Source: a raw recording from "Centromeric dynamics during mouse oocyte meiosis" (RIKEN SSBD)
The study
Confocal time-lapses of living mouse oocytes in meiosis, on SUMO, PIAS ligases, Sgo2 and PP2A at centromeres, and on centromeric cohesion.

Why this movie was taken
It is one of several raw recordings of oocytes expressing a PIAS ligase (PIAS1, PIAS2 or PIAS4) fused to mEGFP, apparently to compare where each goes during meiosis; the file name links it to Figure S1A. This oocyte expresses mEGFP-PIAS2; no other treatment, strain or genotype is given. Left panel: fluorescence, a maximum projection of 17 planes 1.5 µm apart, so depth is lost and objects at different heights can overlap. Green is mEGFP-PIAS2; magenta is not named for this set and is probably H2B-mCherry (chromosomes). Right panel: transmitted light, middle plane only. 0.166 µm per pixel, field 43 µm. 220 frames, about 3.03 min apart, 0 to 663.3 min; time zero is the first frame, whose meiotic stage is not recorded. Jumps of the whole field are probably microscope re-centring. Smoothed, gamma 0.8, one fixed contrast per channel for this movie, so a weak channel can show mostly background; bleaching uncorrected. Two frames are missing and black.
Question the movie was meant to answer (inferred): where is mEGFP-PIAS2 in the oocyte relative to the chromosomes, and does this change over the recording?

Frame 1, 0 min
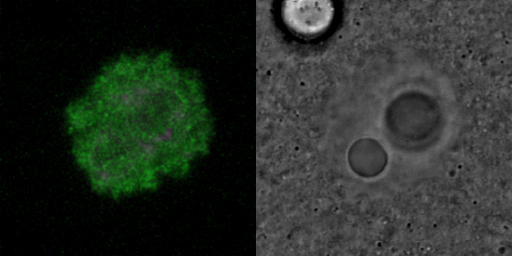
This mouse oocyte is still in prophase I arrest or only just leaving it: its nucleus, the germinal vesicle, appears intact. The oocyte holds its paired homologous chromosomes here until falling cAMP allows CDK1 activation. The envelope then breaks down, chromosomes condense, a spindle assembles and homologues separate, with one set going to a polar body. Sister chromatids must stay joined at centromeres until meiosis II, so in meiosis I Sgo2 and PP2A shield centromeric cohesin from separase (PMC12436617). PIAS proteins are SUMO E3 ligases, which help attach SUMO to target proteins, so where PIAS2 sits limits where it could act. The recording asks whether it associates with chromosomes or centromeres as meiosis proceeds.

At present, mEGFP-PIAS2 is concentrated throughout a nucleus about 24 µm across and is almost absent from the cytoplasm, consistent with active nuclear import. Transmitted light shows organelle-poor nucleoplasm within granular cytoplasm, and two smooth, round nucleoli. PIAS2 is dimmer over the larger one but only marginally so over the smaller, so it is probably largely excluded from them, with the projection adding signal from above and below. The probable H2B signal forms only faint patches, some beside the nucleoli, consistent with uncondensed chromatin. PIAS2 shows no clear enrichment on them. The nuclear outline is uneven, which may reflect a folded envelope, but one frame cannot show that breakdown is beginning.

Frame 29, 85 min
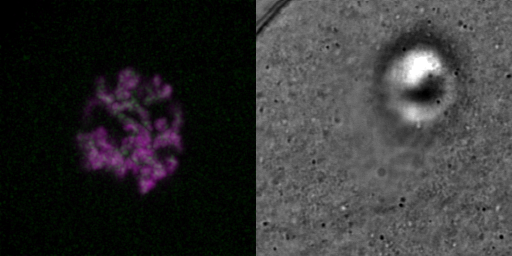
The oocyte has resumed meiosis and broken down its germinal vesicle, so prometaphase I is beginning. Nucleus and nucleoli changed little until about 42 min. By 58 to 64 min chromatin foci were sharper and PIAS2 had become patchy, and from about 67 min it dimmed and drew into strands, although transmitted light still showed a nuclear boundary at 73 min. Soluble PIAS2 was therefore probably already leaking through a more permeable envelope, though some may have shifted onto chromatin.

The boundary and smaller nucleolus are lost by 76 min. The larger nucleolus lingers as a fading shadow at 76 min and has dispersed by 79 min. This order fits CDK1 activation, which in other work disassembles pores, lamina and nucleoli. The probable H2B signal now marks thick, condensed chromosomes clustered across about 20 µm, brighter probably because compaction concentrates histone, perhaps with continued H2B synthesis.

Most PIAS2 has probably diluted into the much larger cytoplasm, but a fraction stays with the chromosomes as thin threads. These are clearest at 73 to 82 min, once the soluble pool has gone, and are already weakening by 85 min. Their pattern differs from H2B, suggesting chromosome axes rather than bleed-through. Distinct centromere spots are not resolved.

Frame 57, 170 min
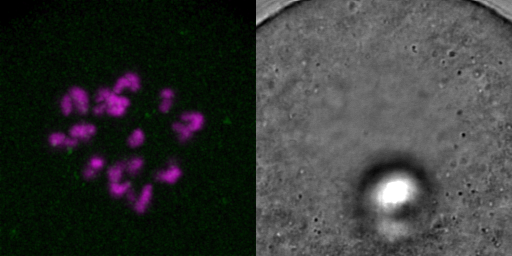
The oocyte is progressing through prometaphase I, as its condensed chromosomes separate from the tangled cluster into discrete bodies. The cluster first tightens to roughly 15 to 18 µm by 100 min, then from about 127 min spreads to about 26 µm. Many bodies are now short and curved or paired, as expected for bivalents still joined by chiasmata. Most lie around a sparser centre, which fits a belt or the surface of a microtubule ball. In other mouse oocyte work, a forming spindle pushes chromosomes outward like this, and that is probably happening here, though microtubules are unlabelled. No metaphase plate has formed.

PIAS2 threads fade steadily and are gone by about 97 min, and no chromosome or centromere enrichment reappears. Cytoplasmic PIAS2 does the opposite: it is weakest around 94 min and roughly doubles in brightness by 170 min. Bleaching therefore cannot explain the loss of threads, which suggests release from chromosomes, although a small bound pool could be undetectable. Simple dilution from the nucleus would not keep raising the cytoplasm for over an hour, so new fusion protein is probably still being translated and maturing, though a change in imaging depth could contribute. With the droplet displaced, no larger nucleolus is visible in the middle plane, supporting its disassembly.

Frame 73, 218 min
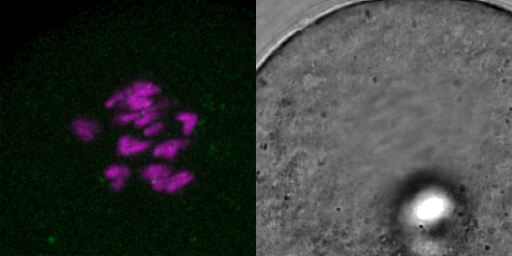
The oocyte is turning its chromosome ball into an oriented, probably bipolar spindle, and is starting to gather its bivalents toward a plate. Until about 185 min the chromosomes stay scattered and point in mixed directions. From 194 to 203 min many lengthen, and by 209 to 218 min most lie parallel on one oblique axis. Faint streaks appear along the same axis in the organelle-poor region, probably microtubule bundles. This agreement supports homologues being pulled toward opposite poles while chiasmata hold them together, though kinetochore attachments are not visible.

The main group has drawn in from about 26 to 16 µm across, most sharply after 209 min, so congression is probably under way. Rotation under projection could contribute, but would not easily explain the shared stretching. One chromosome remains apart, toward one probable pole, so alignment is incomplete and there is no compact metaphase plate.

PIAS2 remains faint and diffuse, with scattered specks but no consistent enrichment on chromosomes, centromeres or the spindle region. Spindle organisation therefore proceeds without detectable PIAS2 recruitment.

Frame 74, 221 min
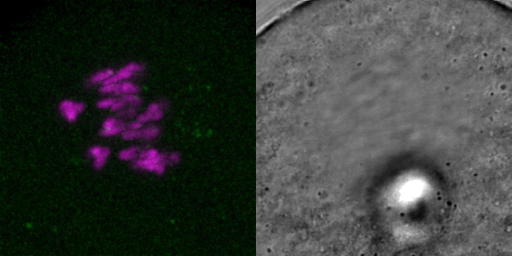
The oocyte is continuing congression in prometaphase I: one bivalent that lay on the far side of the group from the isolated chromosome has moved inward. After allowing for the whole-field shift, it travelled roughly 2 to 3 µm in three minutes, and changed from bent to elongated along the shared oblique axis. This fits its two homologues gaining attachments to opposite poles, though kinetochores and microtubules are unlabelled and some turning in depth is possible. Most other bivalents now lie nearly parallel in a ragged band across that axis, so a plate is forming.

The isolated chromosome has not closed its gap. It and another body on the same side remain compact, perhaps because they lack balanced bipolar tension.

Some mEGFP-PIAS2-channel specks persist beyond the opposite side of the band, but others lie far from the spindle region, so they may be aggregates or autofluorescent granules. PIAS2 is still not detectably enriched on chromosomes or centromeres.

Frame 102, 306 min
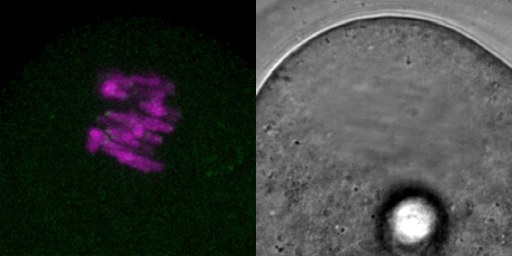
The oocyte is still in prometaphase I: its spindle keeps most bivalents under tension, but the plate stays unsettled. The isolated bivalent joins the group by 236 min. A compact body then lies several micrometres toward the same probable pole at 264 min, draws back by 279 min and reaches the band's edge by 306 min. This fits attachments being lost and remade, as error correction would do, though identities are uncertain. The band is about 17 µm deep along the axis until 296 min and about 14 µm at 306 min, and no homologues have separated.

The spindle also turns by roughly 35 to 40°: bivalents and microtubule-like streaks change tilt together, while the droplet's bearing shifts little, arguing against simple rolling of the oocyte. The chromosomes come nearer the visible cortex too, with the group's centre going from about 21 to 16 µm away. This fits early spindle migration, although one projected view cannot exclude a change in the oocyte's orientation.

The main PIAS2-channel speck cluster stays about 13 to 17 µm from the band's centre and follows this turn until it fades at 306 min. That weakens my earlier reading of unrelated specks and suggests association near one pole, although pole-gathered autofluorescent vesicles remain possible. A few weak PIAS2 spots become detectable on the chromosomes in the last ten minutes, but steady centromere enrichment is not established.

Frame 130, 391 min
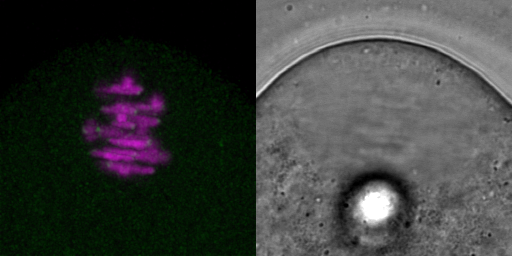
The oocyte remains in prometaphase I: its spindle stretches the bivalents into a more regular, nearly parallel plate, but alignment is still incomplete. Compact bodies stand out on opposite sides by 363 to 376 min and lie closer to the band by 391 min. This again fits attachments being corrected, although turning in depth could contribute. The spindle axis also swings by roughly 15 to 20°, mainly after 348 min, with bivalents and microtubule-like streaks turning together. No homologues have separated, so chiasmata probably still resist the pull.

The weak mEGFP-PIAS2 spots seen at 306 min persist and strengthen on the chromosomes, becoming distinct by about 321 to 340 min. Several sit at the pole-facing ends of stretched bivalents, where mouse telocentric chromosomes place their centromeres, suggesting a small centromeric or kinetochore-associated pool. Spots within the band may be overlapping ends in projection. Selective spots argue against H2B bleed-through, but not every end is marked.

The pole-side speck cluster reappears at 333 to 363 min, then fades, so its disappearance at 306 min was not final.

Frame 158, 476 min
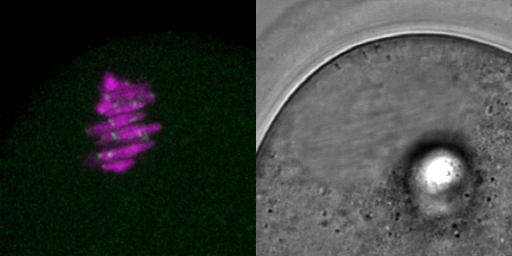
The oocyte is approaching metaphase I: its last stray bivalents join the plate, and no homologues have separated. Compact bodies project on both sides at 406 min and one still lags at 418 min, but from 433 min all lie in or against the band, whose depth falls from about 15 to 13 µm. This fits most bivalents having gained balanced tension, although turning in depth could contribute. Anaphase has not begun.

The bivalents and microtubule-like streaks tilt together by about 20 to 30° until 460 min, then swing partly back. The chromosomes also shift about 8 µm sideways relative to the oocyte outline, mostly by 448 min. Rolling of the oocyte could explain much of this, so it is not clear evidence of spindle migration toward the cortex.

mEGFP-PIAS2 spots become more numerous and distinct on the chromosomes, strengthening the case for a small bound pool. Many now sit inside the band rather than at pole-facing tips, so centromeres remain plausible but sites along chromosome arms or axes cannot be excluded in projection.

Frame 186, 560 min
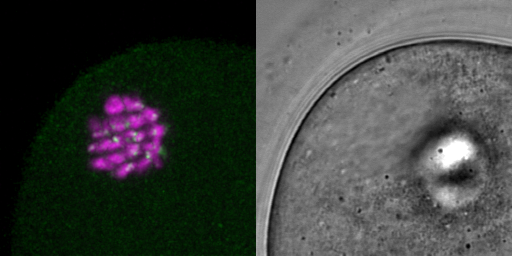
The oocyte is still holding its homologues together at or near metaphase I, while its spindle probably tips in depth. The plate's in-plane length shrinks from about 17 to 14 µm, and the long parallel bivalents become shorter, beaded bodies in a rounder group. A partly end-on view explains this better than lost tension, because rows of bivalents persist. Early homologue separation could also look beaded, but no two sets have moved apart, so anaphase is not evident. The spindle axis also steepens by roughly 20 to 25° until 533 min, then swings partly back. The droplet changes appearance too, so rolling of the oocyte may contribute. The chromosomes come no clearly closer to the cortex in this view.

mEGFP-PIAS2 spots persist and become more numerous in view. Several lie at outer bivalent ends at 533 to 545 min, mainly toward one pole, favouring centromeres. By 560 min many overlie the group's interior, as tipped ends would in projection, though chromosome arms cannot be excluded.

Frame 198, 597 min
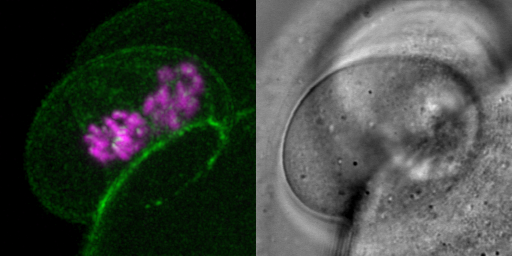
The oocyte has entered anaphase I, so separase has probably cut arm cohesin after the APC/C became active. Short bodies in the plate become more numerous in view, from about 24 at 560 min to 35 or more by 578 to 585 min. Because the spindle probably pointed partly along the line of view, homologues may therefore have begun parting in depth before 585 min, when the group is longer and more open. Two sets are distinct by 588 min and lie about 12 µm apart at 597 min.

The cortex bulges abruptly over the spindle by 578 min, then grows into large overlapping lobes. In other mouse oocytes, Cdk1 inactivation at anaphase triggers actin-driven spindle movement that pushes the cortex out (PMC6168559), and polar-body extrusion here probably works the same way. Both sets overlie the main lobe in projection, so I cannot tell whether one remains in the oocyte or both are being expelled; completed cytokinesis is not shown.

mEGFP-PIAS2-channel signal brightens at the bulging cortex from 582 min and then outlines the lobe base, partly as an oblique loop, probably the ingressing furrow. Apposed or edge-on cortex could brighten it without specific recruitment. PIAS2 spots persist on separated chromosomes, more clearly in one set, perhaps because of depth. That fits a retained centromeric pool without proving it.

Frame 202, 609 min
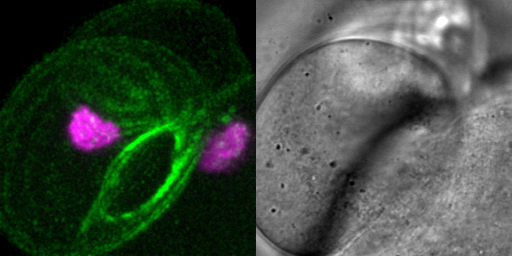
The oocyte is moving through late anaphase I into telophase while a cytokinetic ring closes between the two homologue sets. They move from about 12 to 23 µm apart, mostly between 600 and 606 min, then slow, which fits spindle elongation, although turning into the image plane could add to the distance. Separate bodies merge into compact masses, and the lobe-side mass tapers toward the furrow, perhaps from trailing arms.

The furrow, outlined in the PIAS2 channel, narrows to a lens about 10 by 20 µm, probably an obliquely viewed actomyosin ring. The sets now lie on opposite sides of it, favouring one in the lobe and one in the oocyte. The lobe keeps swelling beyond about 35 µm, so this division may be less asymmetric than usual. Brighter furrow signal could reflect overlapping cortex; some striations may be cortical outlines from successive planes.

PIAS2 spots become few and inconsistent on the masses, so centromeric retention is no longer clear: release or compaction could explain it.

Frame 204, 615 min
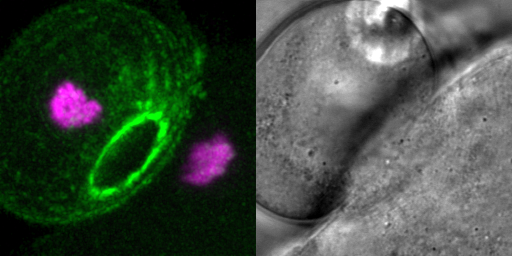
The oocyte is in telophase I, with its furrow closing slowly around the cytoplasm between the two homologue sets. The ring outlined in the PIAS2 channel shrinks from roughly 19 by 9 µm to 17.5 by 7.5 µm and becomes more evenly bright, as expected if an actomyosin ring is pulling cortex into a tighter fold. Its long axis shortens mainly before 612 min and its short axis afterwards, so some change in tilt may contribute. The bridge remains wide open, so cytokinesis is incomplete.

The sets separate from about 23 to 25 µm by 612 min, then hold that distance, which suggests spindle elongation is ending. The line joining them also turns about 15° closer to perpendicular to the ring, perhaps as the narrowing furrow straightens the spindle. In transmitted light, a deep cleft separates the large lobe from the oocyte, supporting an unusually large polar body.

Both masses stay compact. PIAS2 shows only faint, irregular specks on them, so centromeric retention remains unresolved; its bright furrow signal may still be folded cortex rather than specific recruitment.

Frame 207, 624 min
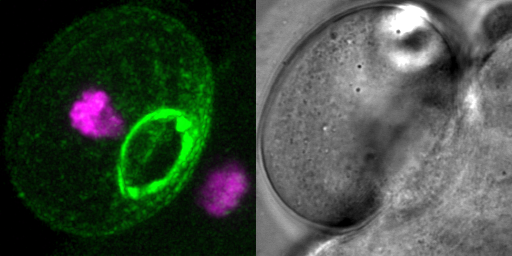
The oocyte remains in telophase I with its cytoplasmic bridge wide open. The furrow loop shortens slightly along its long axis, from about 17.5 to 16.5 µm, but its short axis widens from about 7.5 to 10 µm, mostly by 621 min. The bridge is therefore probably turning more face-on, with slow constriction at most, although true relaxation cannot be excluded. This weakens my earlier use of the short axis as evidence of closure. A tilt also fits the dimmer, blurrier oocyte-side chromosomes, which may now lie deeper, and the less distinct cleft in the middle plane.

The homologue sets stay about 25 µm apart, so spindle elongation has probably ended.

PIAS2-channel signal thickens at several places on the ring, as folded or overlapping cortex could, without proving recruitment. A faint streak also appears across the opening, perhaps spindle midzone or underlying cortex. Chromosomal PIAS2 remains limited to weak specks.

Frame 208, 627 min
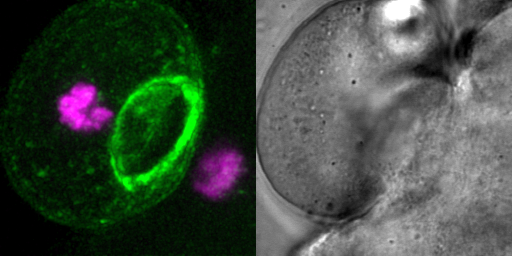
The oocyte is still in telophase I, and its furrow outline is suddenly wider, which shows that the bridge is not closing steadily but not that it is reopening. The loop grows from about 16.5 by 10 µm to 20 by 11–13 µm in one three-minute interval. Turning can change the short axis of a round ring but should not lengthen its long axis, so some relaxation is possible. However, the ring also shows a doubled outline on its lobe-facing side and more haze across the opening, as two cortical edges of a fold coming apart would. A loop drawn by different parts of that fold could look larger without the contractile ring itself loosening. One interval cannot separate these, and cytokinesis failure is not shown.

The homologue sets stay about 25 µm apart, so the spindle does not visibly shorten. The lobe-side mass resolves into a main cluster and a smaller part toward the furrow, more likely refocusing than decondensation.

PIAS2-channel signal spreads more evenly along the lobe's far rim, consistent with obliquely viewed cortex. Chromosomal PIAS2 stays weak.

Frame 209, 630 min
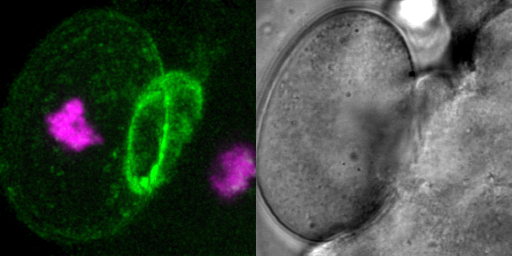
The oocyte's division site swings into a more side-on view, so the furrow loop narrows without proving closure. The ring and the line between homologue sets turn the same way by roughly 10 to 20°. The sets' projected distance grows from 25 to at least 28 µm, one being cut by the field edge. The loop's short axis falls from 11–13 to about 7 µm, as expected for a ring tipping edge-on, although renewed spindle elongation could contribute to the wider gap between sets. Its long axis also falls, from about 20 to 18 µm, so the widening at 627 min did not last and gives no sign of a regressing furrow. The bridge remains open.

The oocyte-side cortex now separates from the ring as a broad, dimmer collar, which supports a fold whose edges were overlapping before. Transmitted light shows a sharp cleft and a small bulge there, favouring folded or blebbing cortex as the source of much PIAS2-channel signal. The lobe-side chromosomes regain a taper toward the furrow, probably trailing arms; chromosomal PIAS2 remains weak.

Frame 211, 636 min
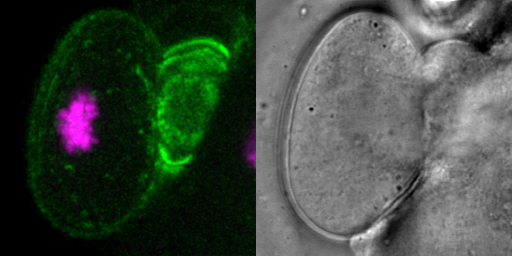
The oocyte is still dividing in telophase I, but its furrow changes too abruptly to show whether the bridge has closed. At 633 min the loop outlined by the PIAS2 channel narrows from about 6.5 to 5 µm across while its length of about 18 µm hardly changes, as a ring tipping further edge-on would. By 636 min the loop is lost, leaving a hazy oval with crescents at its ends. Lobe and oocyte cortices pressed together and seen obliquely would look like this, and transmitted light shows a deeper notch and a boundary along much of their contact. However, the cell edge's changed contrast suggests a shift in focal depth, so parts of the ring may have left the imaged stack. No midbody-like spot marks abscission.

The lobe's chromosomes lose their taper and form a compact band facing the division site. Trailing arms may have been drawn in, or the mass may have turned; their shape says nothing about metaphase II in the oocyte. The sets lie at least about 29 µm apart, with the oocyte's own set nearly outside the field, consistent with turning or further elongation. PIAS2 is not clearly detectable on the lobe's chromosomes.

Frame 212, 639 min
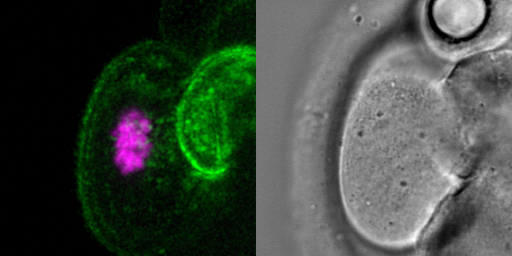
The oocyte's division site comes back into view as a continuous rim about 21 µm long, so the bridge is no more demonstrably closed than before. The contact between the two compartments turns more face-on: the PIAS2-channel rim forms a smooth arc around hazy cortex, and its near edge lies about 8 µm from the lobe's chromosomes instead of 13 µm. Tilt is more likely than refurrowing because the whole field and focal depth also shift, and both clefts persist in transmitted light. A thin line within the rim is probably a cortical fold; no midbody is evident.

The lobe's chromosomes stay compact at about 6 by 11 µm, so no decondensation appears. Their compartment is bounded on all visible sides and about 20 µm wide, while the oocyte's own set has left the field.

Weak PIAS2 patches reappear on the lobe's chromosomes, mainly on the furrow-facing half. A retained pool is possible, but increased haze nearby makes overlap or focus a plausible cause.

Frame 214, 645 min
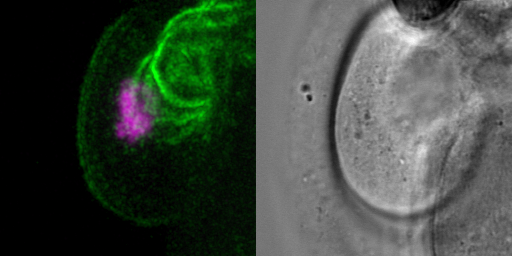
The oocyte's two division compartments are overlapping more along the line of view, so this interval gives no reliable sign of further cytokinesis. By 645 min the clefts seen in the middle plane at 639 have faded and the lobe's rounded edge extends across the neighbouring cytoplasm, as if the lobe were rolling over or under the oocyte. The PIAS2-channel rim gains several roughly parallel arcs on its chromosome-facing side, most clearly in the last three minutes. These are probably sloping cortex caught in successive planes, or membrane folds, rather than new furrows. The rim is partly outside the field, so its size cannot be used to judge constriction, and no midbody is visible.

The lobe's chromosomes remain compact at about 6 by 11 µm but look dimmer and less sharp, probably from depth rather than decondensation. Their centre now lies about 6 µm from the rim instead of 8 µm, consistent with tilt. A pale PIAS2-channel patch on their furrow-facing side adjoins the new arcs, so overlapping cortex explains it better than renewed centromeric recruitment.

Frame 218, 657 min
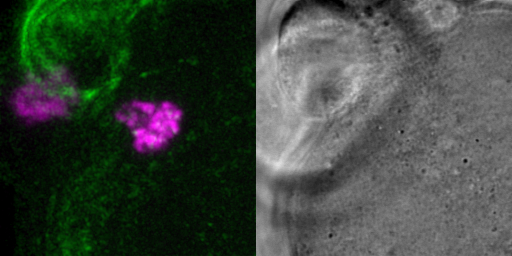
The oocyte is still in telophase I, and its lobe is tipping further over the main cell. This brings the retained homologue set into view, in the larger cytoplasm beyond the rim. The gap from the lobe set's centre to the retained set's near edge shrinks steadily from about 20 to 12 µm between 648 and 657 min, leaving centres about 19 µm apart. Turning in depth explains this best: the lobe set blurs and slides under or over the rim while the retained set is sharp. Some spindle shortening or lobe retraction cannot be excluded.

The PIAS2-channel rim looks like a wide loop by 654 min, matched by a rounded boundary in transmitted light that lies within the lobe's larger outline. It may therefore enclose a separate rounded body pressed against the division site, rather than mark the cytokinetic ring alone. A small bright spot on it is probably a fold, so abscission remains undemonstrated.

The retained chromosomes stay condensed, as resolvable clumps. Several weak PIAS2 spots lie on them away from folded cortex, so a small bound pool probably persists, though not clearly at centromeres.

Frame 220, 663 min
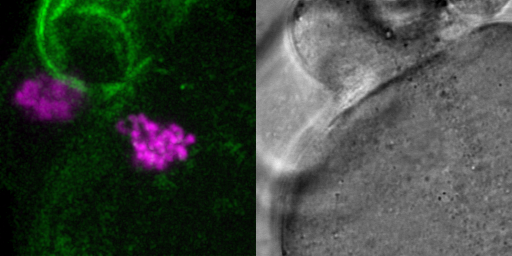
The oocyte is still finishing meiosis I, and its lobe now looks more completely partitioned from the main cell. By 663 min a sharp cleft runs almost continuously along the main cell's edge, with a short PIAS2-channel band along it where cortices meet. A bridge could persist in another plane, and no midbody shows, so abscission remains undemonstrated. Tilt or refocusing could reveal an existing cleft.

The wide PIAS2-channel loop now matches the outline of a rounded body beside the cleft. The expelled chromosomes lie against its outside, probably in the neighbouring paler compartment, so the rounded body may be chromosome-free and the material pushed out of the oocyte may be divided in two.

The sets stay about 20 µm apart. The retained set spreads from roughly 11 to 13 µm into distinct beaded bodies: its chromosomes remain condensed, as expected between meiotic divisions, but form no clear metaphase II plate. Their PIAS2 spots become hard to detect by 663 min, so persistent centromeric retention remains unproven.

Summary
A mouse oocyte leaves prophase arrest by dissolving its nucleus, condensing paired homologues, placing them under spindle tension and then separating them in an asymmetric division. Here the nuclear boundary was last seen at 73 min and both nucleoli had dispersed by 79 min. Condensed chromosomes spread into a ball by 170 min, and bivalents became stretched along a common axis by 218 min. They then spent several hours congressing, with stray bivalents leaving and rejoining the band and the spindle axis turning repeatedly, which fits attachment correction. Meanwhile the chromosomes came closer to the visible cortex, from about 21 to 13 µm, consistent with spindle migration. The plate was most orderly from about 433 min. The cortex bulged by 578 min, and two homologue sets were distinct by 588 min. They reached about 23 µm apart by 609 min while a furrow formed between them, outlining a broad, open bridge. One set entered a large lobe, which looked more partitioned at 663 min. The retained chromosomes stayed condensed, but neither abscission nor a metaphase II plate was shown.

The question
The movie answers this partly. PIAS2 fills the nucleus at 0 min, is dim over the larger nucleolus and is not enriched on chromatin, then disperses at nuclear breakdown. Its cytoplasmic signal is weakest near 94 min, about doubles by 190 min and rises further, probably through continued synthesis. Thin threads accompany chromosomes from about 70 min and are gone by 97 min. Weak chromosomal spots appear from about 300 min, are distinct by 340 min and brighten until anaphase, so they are not fading remnants. Some lie at pole-facing bivalent ends, so a centromeric pool is plausible. Without a centromere marker, and in projection, this is unproven. After anaphase these spots become inconsistent (609, 630, 663 min), and changing depth means their absence may reflect detection. A second PIAS2 oocyte of the set (recording L2) also loses its nuclear signal and gains chromosomal spots before anaphase. Later it shows strong signal on the retained chromosomes but little on those of the polar body. PIAS2 association with chromosomes is therefore probably re-established after meiosis I, beyond the end of this recording.

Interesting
1. PIAS2-channel threads stand out on condensing chromosomes for about 25 min, then vanish while cytoplasmic PIAS2 begins to rise. They could be a transient chromosome-axis pool, perhaps a site of SUMO modification. Confidence is high for the threads, low for axes. Test by co-imaging REC8 or staining SYCP3, and comparing ligase-dead PIAS2.

2. Specks near one probable spindle pole follow the spindle's turn (221 to 306 min). They could be PIAS2 at microtubule-organising centres, or autofluorescent vesicles carried there. A similar cluster near the chromosomes in an mEGFP-PIAS1 oocyte (L11) suggests they are not specific to PIAS2. Confidence is low. Test with pericentrin staining, and mEGFP-only and uninjected oocytes.

3. The cortex and furrow become bright in the PIAS2 channel during a large lobe's formation (609, 630 min), more than tenfold above cytoplasm at their peak. The second PIAS2 oocyte (L2) divides with a boundary only about twofold above cytoplasm, so bright furrow signal is not a constant feature of PIAS2. PIAS2 may reach the cortex here, but folded or edge-on cortex, or disturbed cytokinesis in this oocyte, could explain it. Confidence is high for the signal, low for recruitment. A link to lobe size is only a guess, since overexpression, injection or imaging could disturb division. Test with a membrane marker for normalisation, mEGFP-only and uninjected controls, PIAS2 dosage and spindle-to-cortex distance measured in 3D.

